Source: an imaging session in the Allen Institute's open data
# A motionless grating sets off a slow sequence among the inhibitory cells of visual cortex

A pattern of stripes turns by a right angle and then stays put. In the primary visual cortex of this mouse, the inhibitory neurons are still working through that event fifteen seconds later. One set bursts at once. A second, near the surface, swells two seconds afterwards while a deeper set falls quiet. The deeper set recovers by about eight seconds. Then a fourth set, about one cell in nine, climbs until the next change knocks it down.

This sequence needs neither licks nor rewards, but it is strong only when the mouse runs. In the longest waits it carries the circuit partway towards its response to a blank screen, although the stripes are still there and the cells can still tell which stripes they are.

## The circuit and the experiment

Cortical inhibitory neurons come in several families. Parvalbumin (PV) cells deliver fast inhibition near the cell bodies of excitatory neurons. Somatostatin (SST) cells inhibit dendrites and also other interneurons. VIP cells and SST cells inhibit each other, and have opposite tastes: SST cells prefer high contrast, whereas VIP cells prefer faint patterns and are suppressed by strong ones (Millman et al., 2020, eLife). Layer 1, at the surface, holds further types that supply prolonged inhibition to dendritic tips.

In this six-month-old male, the calcium indicator jGCaMP8s was targeted to all inhibitory families without distinguishing them, so every family name attached to a cell below is a guess. Eight stacked planes, 400 µm wide and 38 to 318 µm deep, were imaged 9.5 times a second for an hour, giving 816 cell bodies. Activity is stated as percent fluorescence above each cell's baseline (ΔF/F), and differences in percentage points.

The mouse was in the first operant stage of a change-detection task, in which a stationary grating fills the screen and a prompt lick after it turns earns water (Garrett et al., 2020, eLife). Licking too early postponed the change, and free drops came with the first five changes and after runs of ten misses. The grating turned 338 times. The median wait between changes was 8.6 s and the longest 39 s. The mouse ran on a disc for 54% of the hour. It answered 72% of changes in the first 23 minutes, against a 24% chance of licking at comparable moments with no change, and only 8% thereafter.

## 1. One change starts four time courses at different depths

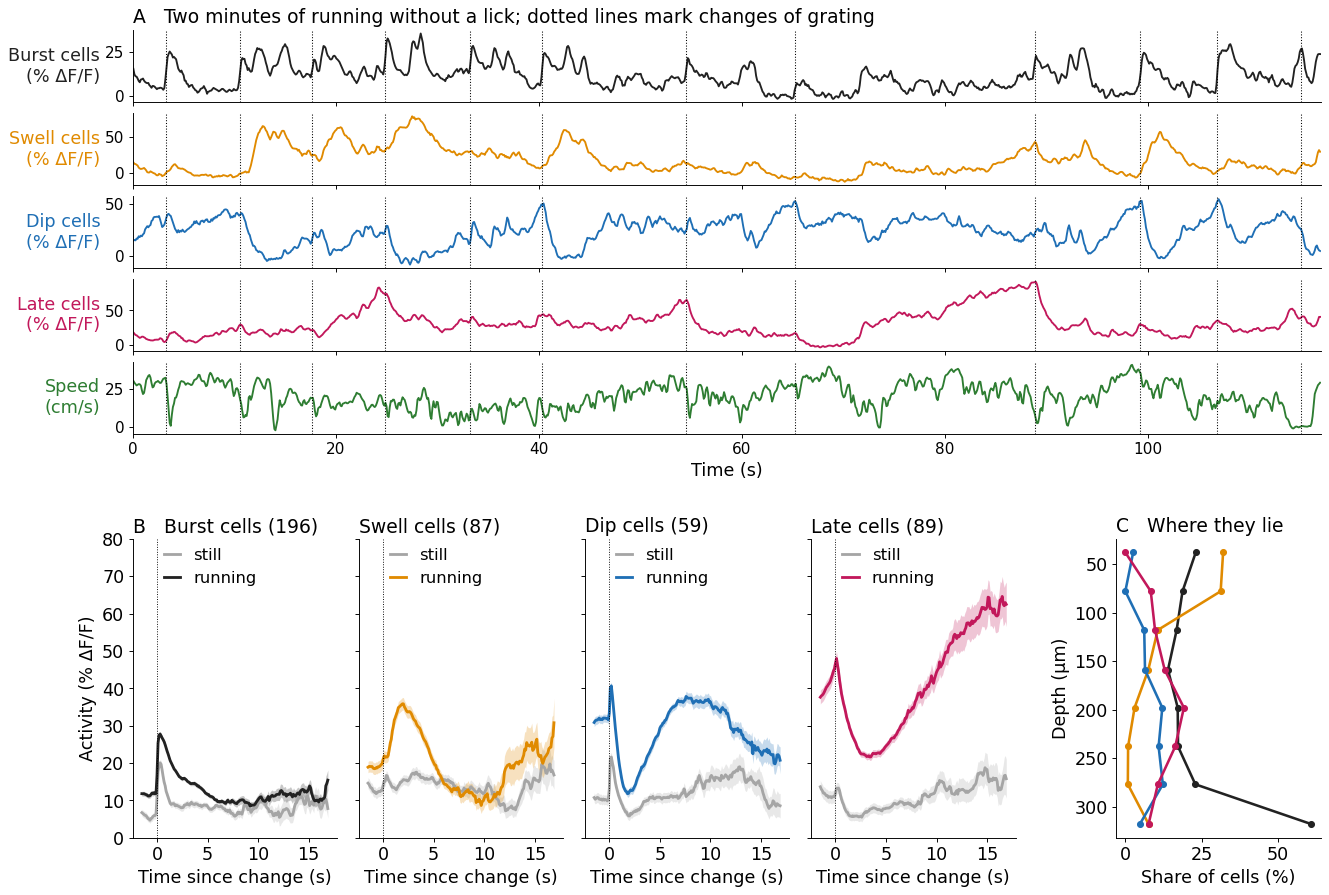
The first reaction was broad. Within half a second of a change, 73% of cells rose reliably and 6% fell. The cells then parted ways, and four groups capture the clearest courses during running (panels A and B; the averages use trials other than those that defined the groups).

Burst cells (196) rose from 12% to 28%, mostly within a tenth of a second, and subsided over several seconds. They made up 61% of the deepest plane and 14 to 23% of the others (panel C). Swell cells (87) barely reacted at first, then rose from 19% to a peak of 36% at 1.9 s. They made up 32% of the two planes nearest the surface and 3% of the four deepest. Dip cells (59) gave a brief blip, fell from 32% to 12% at 1.8 s, and rebounded to 37% by 8 s. All but two lay deeper than 100 µm. Late cells (89) were lowest at about 3.5 s and then climbed. They were commonest near 200 µm and absent from the top plane.

These groups are cuts through a continuum, and 385 cells with weaker responses fall outside them. Yet almost no cell was indifferent. Of 172 cells with no reliable immediate response, 147 had a reliable slow one. Only five cells in all showed neither a timed response nor a preference among the gratings.

Running left the burst alone: it averaged 6 points across all cells whether the mouse ran or stood. What running added, perhaps through the arousal that comes with it, was most of the slow part. In the still mouse the swell shrank from 17 points to 2, and the dip from 18 to 3. Over the first eight seconds the population accordingly revealed the time since the last change, on held-out trials, with a median error of 0.8 s during running and 1.5 s during stillness, against 2.0 s for a fixed guess.

The burst probably reflects feedforward drive, strongest near the thalamic input layer, with PV cells its likeliest carriers. For the slow part there is a partial precedent. During ten seconds of a high-contrast drifting grating, most SST cells weaken while VIP and PV cells strengthen (Heintz et al., 2022, Nature Communications). That suits late cells if they are VIP cells, but not fading burst cells if they are PV cells, nor rebounding dip cells if they are SST cells. Here, moreover, the courses are not simple rises and falls: swell and dip cells each reverse direction at least twice.

## 2. Late cells climb through the wait, and a new grating resets them

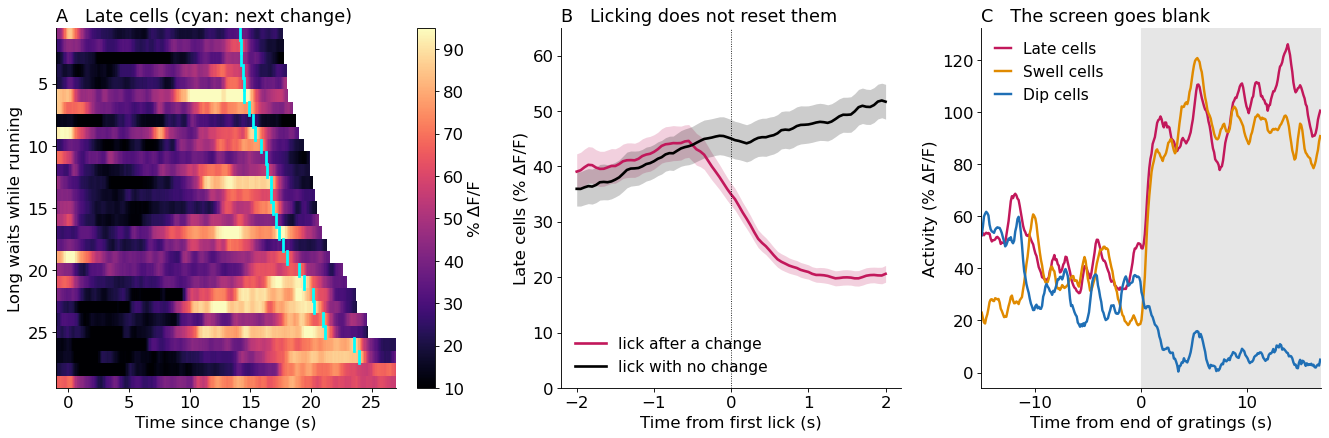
In 29 waits of at least 14 s with the mouse running, late cells rose from 21% at 3–6 s to 55% at 11–14 s. They rose in 26 of the 29 (panel A), and under all four gratings. The timing was loose. They typically passed 20 points above their trough at 9.9 s, with the middle half of waits spanning 7.5 to 11.5 s. The next change brought them down every time, on average from 70% to 26%, with half of the fall done in 0.7 s. In 22 equally long waits with the mouse still, they gained only 5 points, and coming to a halt in mid-wait lowered them by about 12.

Acceleration does not explain the climb, which was 32 points when the mouse sped up and 35 when it slowed. Premature licks prolonged about half of these waits, but the climb was as large without them. Nor does it come from stray light from the neuropil, the mesh of fibres around each cell. The cells' uncorrected fluorescence rose 14% while their surroundings rose 2%.

The mouse supplied its own control for the reset. On 47 occasions it braked briefly and licked when nothing had changed, and the late cells kept climbing, gaining 10 points. Around licks that followed a real change they lost 21 (panel B). Changes that drew no lick also reset them. The reset therefore belongs to the stimulus.

A ramp before a rewarded event suggests anticipation, and VIP cells in trained mice do ramp between familiar flashed images (Garrett et al., 2020). But this ramp showed no tie to performance. It was 34 points while the mouse worked for water and 34 points after it had largely quit. Its height before a change predicted neither whether the mouse would lick nor how quickly (correlation with reaction time, 0.01). The simpler guess is that late cells are VIP-like neurons, excited by running and held down by a fresh grating, which escape as visual drive adapts. An automatic expectation, indifferent to reward, remains possible.

## 3. Surface and deeper cells sit on a see-saw

During running, swell cells and dip cells were near mirror images. The two group averages correlated at −0.70, and 92% of pairs with one cell from each group were negatively correlated. The opposition went beyond their average responses to a change. With the effects of grating, elapsed time and speed removed, the correlation was still −0.60. In the still mouse it weakened to −0.16.

Movement of the brain could brighten one depth while dimming another, but swell and dip cells sharing the same middle planes were just as opposed (−0.72). The neuropil around the two groups moved together (+0.94), and the cells stayed opposed even with that shared light left in (−0.39). Braking alone did not tip the see-saw either: spontaneous slowdowns shifted each group by a few points at most.

The tilt was not fixed, however. The swell was 28 points for one grating and 3 for another, whereas it bore no reliable relation to how hard the change made the mouse brake. It thus seems to depend more on the image than on the animal's reaction.

A plausible mechanism is inhibition between interneurons. In auditory cortex, SST cells tightly control the sensory responses of layer 1 interneurons (Abs et al., 2018, Neuron). If dip cells are SST cells, their pause would release the layer 1 and upper VIP cells above them. SST cells are also known to grow more active for gratings made familiar over days, a signature that develops over the first seconds of viewing (Hayden et al., 2021, Journal of Neuroscience), which would fit the rebound. The two groups turned within one imaging frame of each other, so this session cannot say whether either drives the other.

## 4. A long-held grating moves the circuit partway towards its blank-screen state

The screen carried no grating for 20 s at each end of the session. When the last grating vanished, late cells leapt to 101% and swell cells to 95%, while dip cells sank to 6% (panel C of the figure above). Their levels during running with gratings in the preceding ten minutes had been 50%, 29% and 39%. The mouse was running more slowly than before, so speed is an unlikely cause. Most ungrouped cells rose as well, which makes the fall of the dip cells, 54 out of 59, the most distinctive feature.

The opening blank agreed in part, although the start of imaging may itself have roused the mouse. With the mouse standing still, late cells sat at 48%, compared with 3% under the first gratings. Swell cells differed much less (19% against 11%). Late cells thus do not need running in order to be active. Running seems rather to hasten their escape from a grating, which in the still mouse came only occasionally: in two very long waits they passed 80%.

Long waits during running moved the circuit towards the blank-screen state. Beyond about 12 s, dip cells sagged and swell cells rose a second time. Across all cells, the departure from average activity correlated with that caused by the final blank at −0.48 when a grating was 6–8 s old, at +0.47 when it was 15–20 s old, and at +0.62 beyond 20 s. The last value rests on 11 waits. A weaker resemblance (+0.36) appeared in passing during the swell. The shift was far from complete, covering a fifth of the way to the blank-screen state at 15–20 s and two fifths beyond 20 s.

This fits the known preference of VIP cells for low contrast, if an unmoving image gradually loses effective contrast. The image did not disappear from the circuit, though. At 15–18 s the cells still identified which of the four gratings was showing in 13 of 13 waits. With only two short blanks to compare against, fading is a suggestion and no more.

## 5. The cells tell twin gratings apart, and one preference partly flips with running

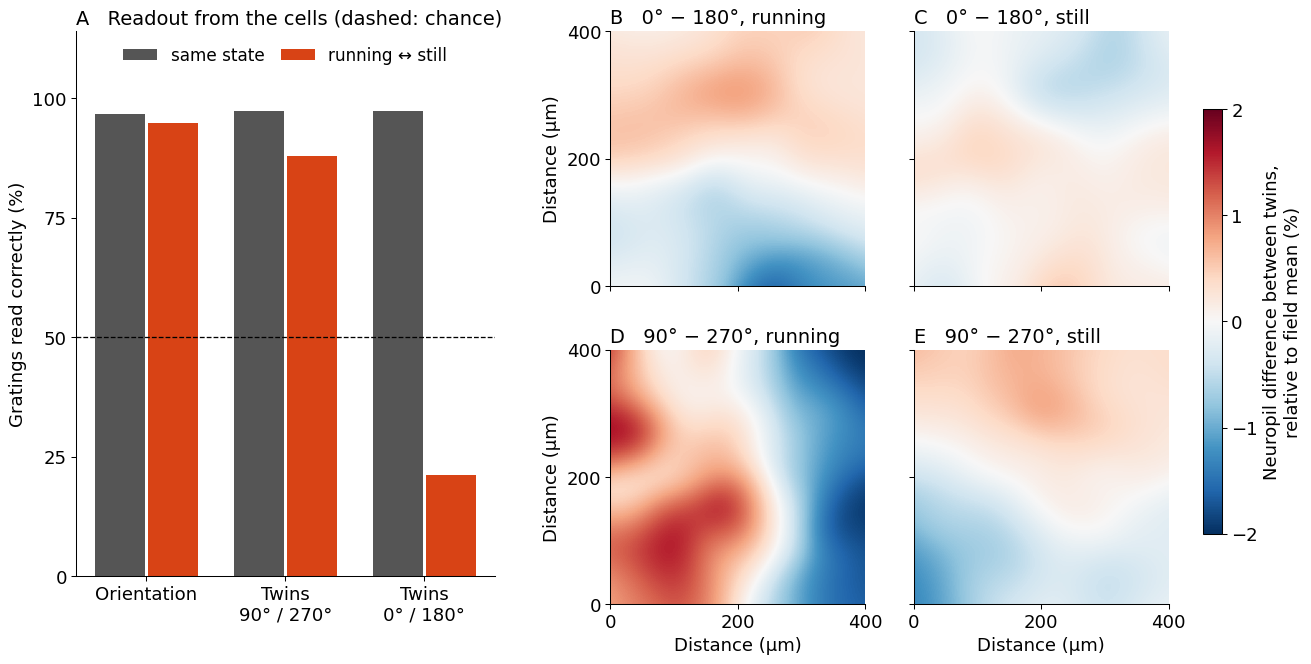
The four gratings form two pairs of twins, labelled 0° and 180°, and 90° and 270°. Twins share an orientation and presumably differ only in where their bright and dark bars fall. Interneurons pool many inputs and might be expected to ignore this. Yet 3 to 7 s after a change during running, 38% of cells distinguished the first pair and 72% the second.

A readout of the population at 5 to 7 s, trained on one part of the session and tested on another, separated the 0° and 180° twins in 97% of trials, provided the mouse was in the same state. Trained on running and tested on stillness, or the reverse, it scored 21%, well below the chance level of 50% (panel A). The pattern had partly inverted. Orientation carried over between states (95%), as did the other pair of twins (88%).

The neuropil offers a clue. During running, its slight preference between twins, about 1% in fluorescence, changed smoothly across the cortex (panels B and D). The gradients for the two pairs ran 97° apart, as expected if perpendicular bars were laid across the cortical map of visual space. In stillness the gradient for the 0° and 180° twins pointed roughly the opposite way, but it was only a third as steep and hard to tell from noise (panel C).

These cells probably keep reporting the local arrangement of light and dark. One guess for the flip is that the eye rests in a different position during running. A shift across one set of bars would exchange those twins while sparing the perpendicular pair. Eye position was not available to test this, and one observation fits poorly: the neuropil gradient of the spared pair turned by about 120° in stillness (panel E), which such a shift would not produce.

## 6. Unanswered changes still reach the cortex and the legs

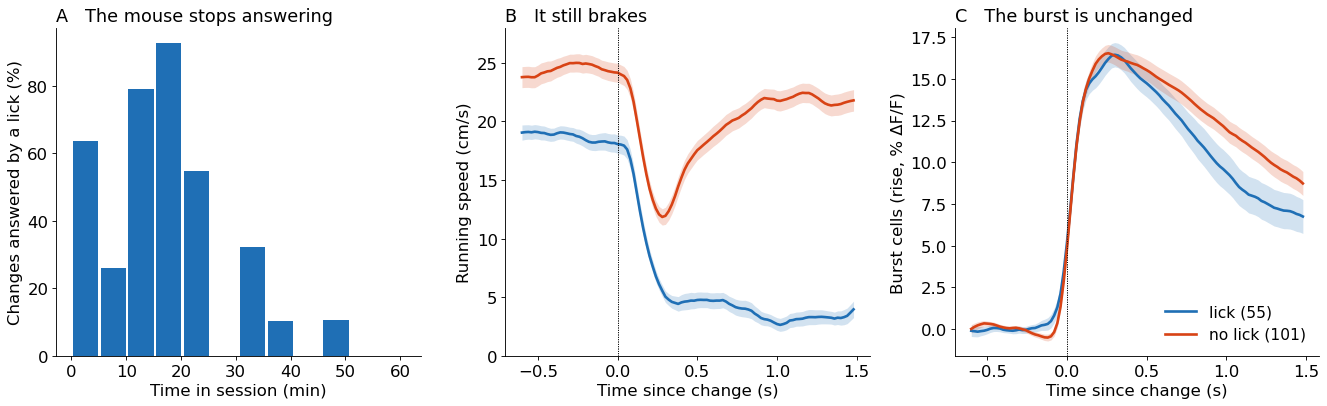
After the mouse stopped licking (panel A), it went on reacting. On 101 changes that drew no lick during brisk running, its speed fell on average from 25 to 12 cm/s, reaching the minimum at 0.28 s (panel B). Real licks came later, at a median of 0.54 s. The mouse slowed by at least a quarter on 83% of these unanswered changes, compared with 13% of moments without a change. Even in the last ten minutes it did so on 60%.

Burst cells made no distinction. Averaged over the first moments after a change, they rose 13.1 points before a lick and 13.4 points when none followed (panel C, where the slow frame rate smears the rise to just before zero). No single cell reliably separated the two outcomes in the first 0.3 s. In the still mouse the burst was larger on answered changes (18 points against 10), but it started from a correspondingly lower baseline.

Most misses during running were therefore not failures to register the change. The mouse had earned most of its 1 ml of water early, and it left 12 of 25 free drops untouched for at least ten seconds, so satiety is the probable cause. Whatever withheld the lick left no mark on this first inhibitory response. Whether the brake is a learned habit or an innate reaction to sudden visual events is unknown.

## 7. In the still mouse, the cells surge together before a lick

Running raised mean activity from 9% to 23%, with 75% of cells reliably more active and 7% less. Both signs are expected from work on identified subtypes (Bugeon et al., 2022, Nature). Stillness was the more synchronous state. Away from changes and licks, fluctuations lasting a few seconds or less correlated at 0.19 between the average pair of cells, against 0.08 during running. Their dominant pattern was unrelated to which cells burst at a change (correlation 0.03).

Some surges preceded action. Before 68 unprompted bouts of licking from rest, the population began to rise out of a lull about 0.4 s ahead of the first lick and gained 10 points, more than the average response to a change. At least a third of the cells rose reliably before the tongue arrived, and this pattern did partly resemble the visual burst (0.44). It is tempting to read this as an imagined change that triggers the lick. But the disc began to twitch at about the same moment, and before unprompted licks during running almost no cell rose reliably and the resemblance vanished (0.03). The surge more probably marks a jump in arousal or the start of body movement, which running has already supplied.

## What the session suggests

In this one mouse, inhibition in the upper visual cortex depended on the age of the image as well as its content, and running brought out that dependence. If the guessed identities hold, a steady scene first recruits fast inhibition, then surface inhibition, then dendritic inhibition from SST cells, and finally VIP cells that relieve it. That last step could raise the sensitivity of a cortex that has seen nothing new for a while. The evidence here is slight: the burst grew only weakly with the preceding level of the late cells (correlation 0.18). Molecular identification of the same cells, together with a record of gaze and pupil size, would test most of this account.

